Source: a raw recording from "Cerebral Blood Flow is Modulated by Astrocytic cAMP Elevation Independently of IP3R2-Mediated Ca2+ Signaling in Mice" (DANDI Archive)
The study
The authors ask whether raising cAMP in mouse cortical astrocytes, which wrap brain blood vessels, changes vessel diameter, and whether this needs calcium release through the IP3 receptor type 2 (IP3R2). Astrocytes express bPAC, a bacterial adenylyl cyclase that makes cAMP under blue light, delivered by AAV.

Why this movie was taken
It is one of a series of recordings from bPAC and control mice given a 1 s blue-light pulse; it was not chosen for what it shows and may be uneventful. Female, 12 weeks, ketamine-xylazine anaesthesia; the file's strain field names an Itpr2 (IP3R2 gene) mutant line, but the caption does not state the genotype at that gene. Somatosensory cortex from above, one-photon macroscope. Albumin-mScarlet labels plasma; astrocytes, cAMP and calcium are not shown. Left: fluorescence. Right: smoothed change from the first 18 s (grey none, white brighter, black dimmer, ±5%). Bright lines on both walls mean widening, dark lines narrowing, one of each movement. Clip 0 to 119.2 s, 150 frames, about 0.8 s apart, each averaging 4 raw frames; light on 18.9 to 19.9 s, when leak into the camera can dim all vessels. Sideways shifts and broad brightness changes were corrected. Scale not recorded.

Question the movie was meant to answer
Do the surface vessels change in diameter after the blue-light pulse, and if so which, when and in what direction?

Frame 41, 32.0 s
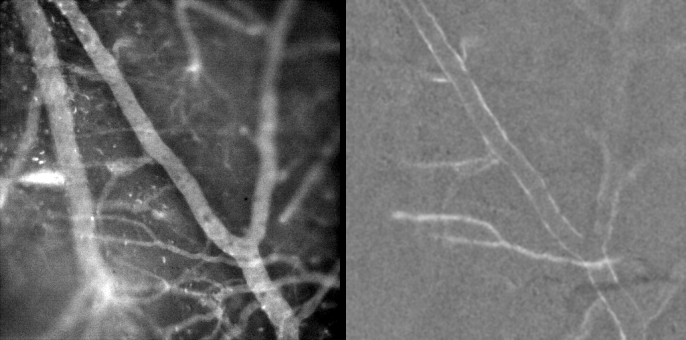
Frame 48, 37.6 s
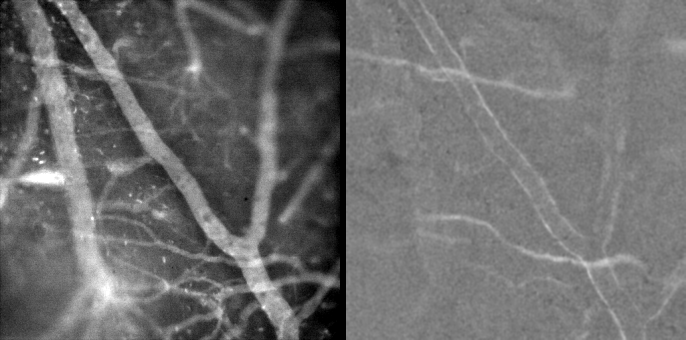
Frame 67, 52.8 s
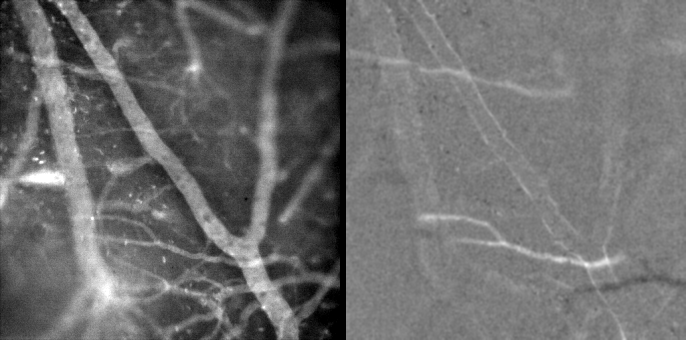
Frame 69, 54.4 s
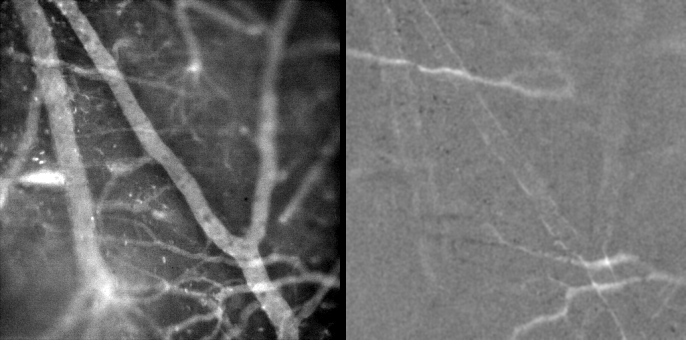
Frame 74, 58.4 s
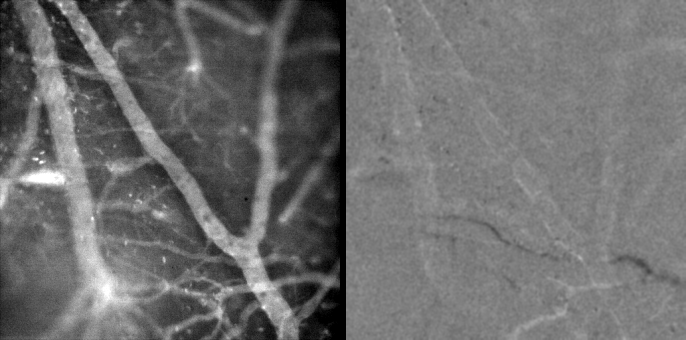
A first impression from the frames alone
One surface vessel tree widens transiently about 5 s after the light, then repeats the event without further light. Seen: paired bright wall lines appear weakly from about 24.8 s, are strong at 32.0-37.6 s, almost gone by 40.8-47.2 s, strong again at 50.4 s, faint near 77 s and clear again at 112.0 s. The left-hand trunk shows almost none of this. Both walls are bright with no dark partner, so it is neither a shift nor a swap of blood content. The repeats cannot each be triggered by light, and each lasts only seconds. Inference: either astrocyte cAMP started a slow oscillation in inflow or tone, or this tree has spontaneous distension events and the first happened to follow the pulse. The restriction to one tree argues against a whole-field artefact. Notes on sibling recordings (two widened, one bPAC mouse did not, two controls quiet) favour a link without proving it.

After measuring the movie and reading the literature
Brain artery tree widens in several brief episodes
In one recording from an anaesthetised mouse, a branching surface vessel that is probably an artery widened slightly about 5 seconds after a blue-light pulse, strongly at 13 seconds, and again at about 51, 77 and 111 seconds; the first response fits what the study set out to test, and the later ones most resemble spontaneous artery fluctuation, which a control recording also shows in a smaller form.

What could not be tested comes first: cause. There is one pulse, 18 s of baseline in the clip, no breathing or blood-pressure record, no stated genotype, and the source paper's text could not be reached.

What is seen is solid for one movie. The Y-shaped tree is steady before the light, about 2% wider from 25 s, 6.3% wider at 32.8 s and near baseline at 40.8 s. It widens again to 5.8% at 51.2 s, 2.6% at 76.8 s and 3.7% at 111.2 s. Both walls move outward in 5 of 5 segments at 5 of 5 episodes, though the smallest wall shifts are within noise. The left trunk shows only a slow rise to 2.5% at 52 s. The first reader's '5 s after light' describes the weak plateau; the strong jump starts about 12 s after.

The processing is unlikely to have produced this. Averaging four raw frames can blunt fast changes but not make two walls move apart. Division of broad brightness and the 18 s reference affect intensity, and the width measure ignores contrast and offset changes while recovering most of a true stretch. Width was measured on the fluorescence panel, not the smoothed difference panel. Global brightness and a 0.02 px residual shift do correlate with width (r=0.45, 0.39), but are too small or of the wrong kind to explain it. The excerpt (raw frames 231-830 of 1600) does limit the baseline.

A link to light is supported in 3 of 4 bPAC movies from 2 of 3 bPAC mice, and 0 of 2 controls. Against it, one bPAC mouse does not respond, the controls are male, and in movie 191 comparison vessels also widen. Astrocyte cAMP as the cause is untested here; direct photodilation is known under this anaesthetic (PMC5290324).

The later episodes need no new cause. Under one event rule, 3 of 5 siblings re-widen late, including control 162 at about 2%. That corrects my first filing and favours spontaneous fluctuation. Against it, the 51 s event is 7 pre-light SD, larger than sibling events after 45 s (at most 4). Spontaneous arteriole dynamics are known from a closely related preparation (PMC10487464) and elsewhere (PMC12096159). Calling the Y arterial is my inference from this behaviour.

What is left as new is a sharp re-widening after an evoked dilation in one movie. The unused 1000 raw frames of the file are the cheapest next test.

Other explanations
A) All events spontaneous, the first coincident with light: about 0.14. For: 18 s of baseline, re-widening in control 162. Against: 3 of 4 bPAC movies and 0 of 2 controls widen after light.
b) The pulse started a lasting slow oscillation: about 0.07. For: the 51 s event exceeds the pre-light range; 195 also re-widens at 80.8 s. Against: irregular intervals (18, 26, 34 s) and similar-sized late events in control 162.
c) Direct photodilation by blue light, known in ketamine-xylazine mice (PMC5290324): about 0.07 as sole cause of the first event. Against: 0 of 2 controls dilate. Light power here is unknown to me.
d) Breathing, gasp, arousal or pressure change: untested; it is one possible cause of the spontaneous part.
e) Motion, focus, brightness or processing artefact: about 0.02.

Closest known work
Nearest: PMC10487464 (opened), apparently closely related preparation with the same plasma label, thinned skull and macroscope. Arterioles were recognised by spontaneous diameter changes over 10 min; astrocyte Gq activation gave no noticeable change versus control. Differs: awake for that part, calcium not cAMP. Left as new: only the detail that one tree re-widened sharply 31 s after an evoked dilation, in 1 movie.
PMC5290324 (opened): blue light dilates arterioles, not veins, in naive ketamine-xylazine mice; focused fibre light, no opsin.
PMC4468581 (opened): ChR2 in astrocytes raises cortical flow, onset about 0.7 s; flow, not diameter, and faster.
PMC12096159 (opened): pial arterioles oscillate at about 0.1 Hz, venules do not notably change; awake amyloid model.
PMC11023696 (search abstract only): visually entrained vasomotion; periodic drive.

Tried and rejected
The upper right arm (Yright_top) could not be measured: the edge finder failed in dim tissue. Some comparison vessels (191 V1 and V2, 158 V, 162 V and L, 188 bottom-left) gave unstable or drifting sub-segment widths; their values are reported where they speak against me but carry little weight. My earlier statement that no sibling re-widens was wrong under a uniform event rule and is withdrawn. Motion, focus, duplicates and contrast were tested as causes and rejected. Thin cross vessels that flicker bright and dark, also before light, were not analysed.

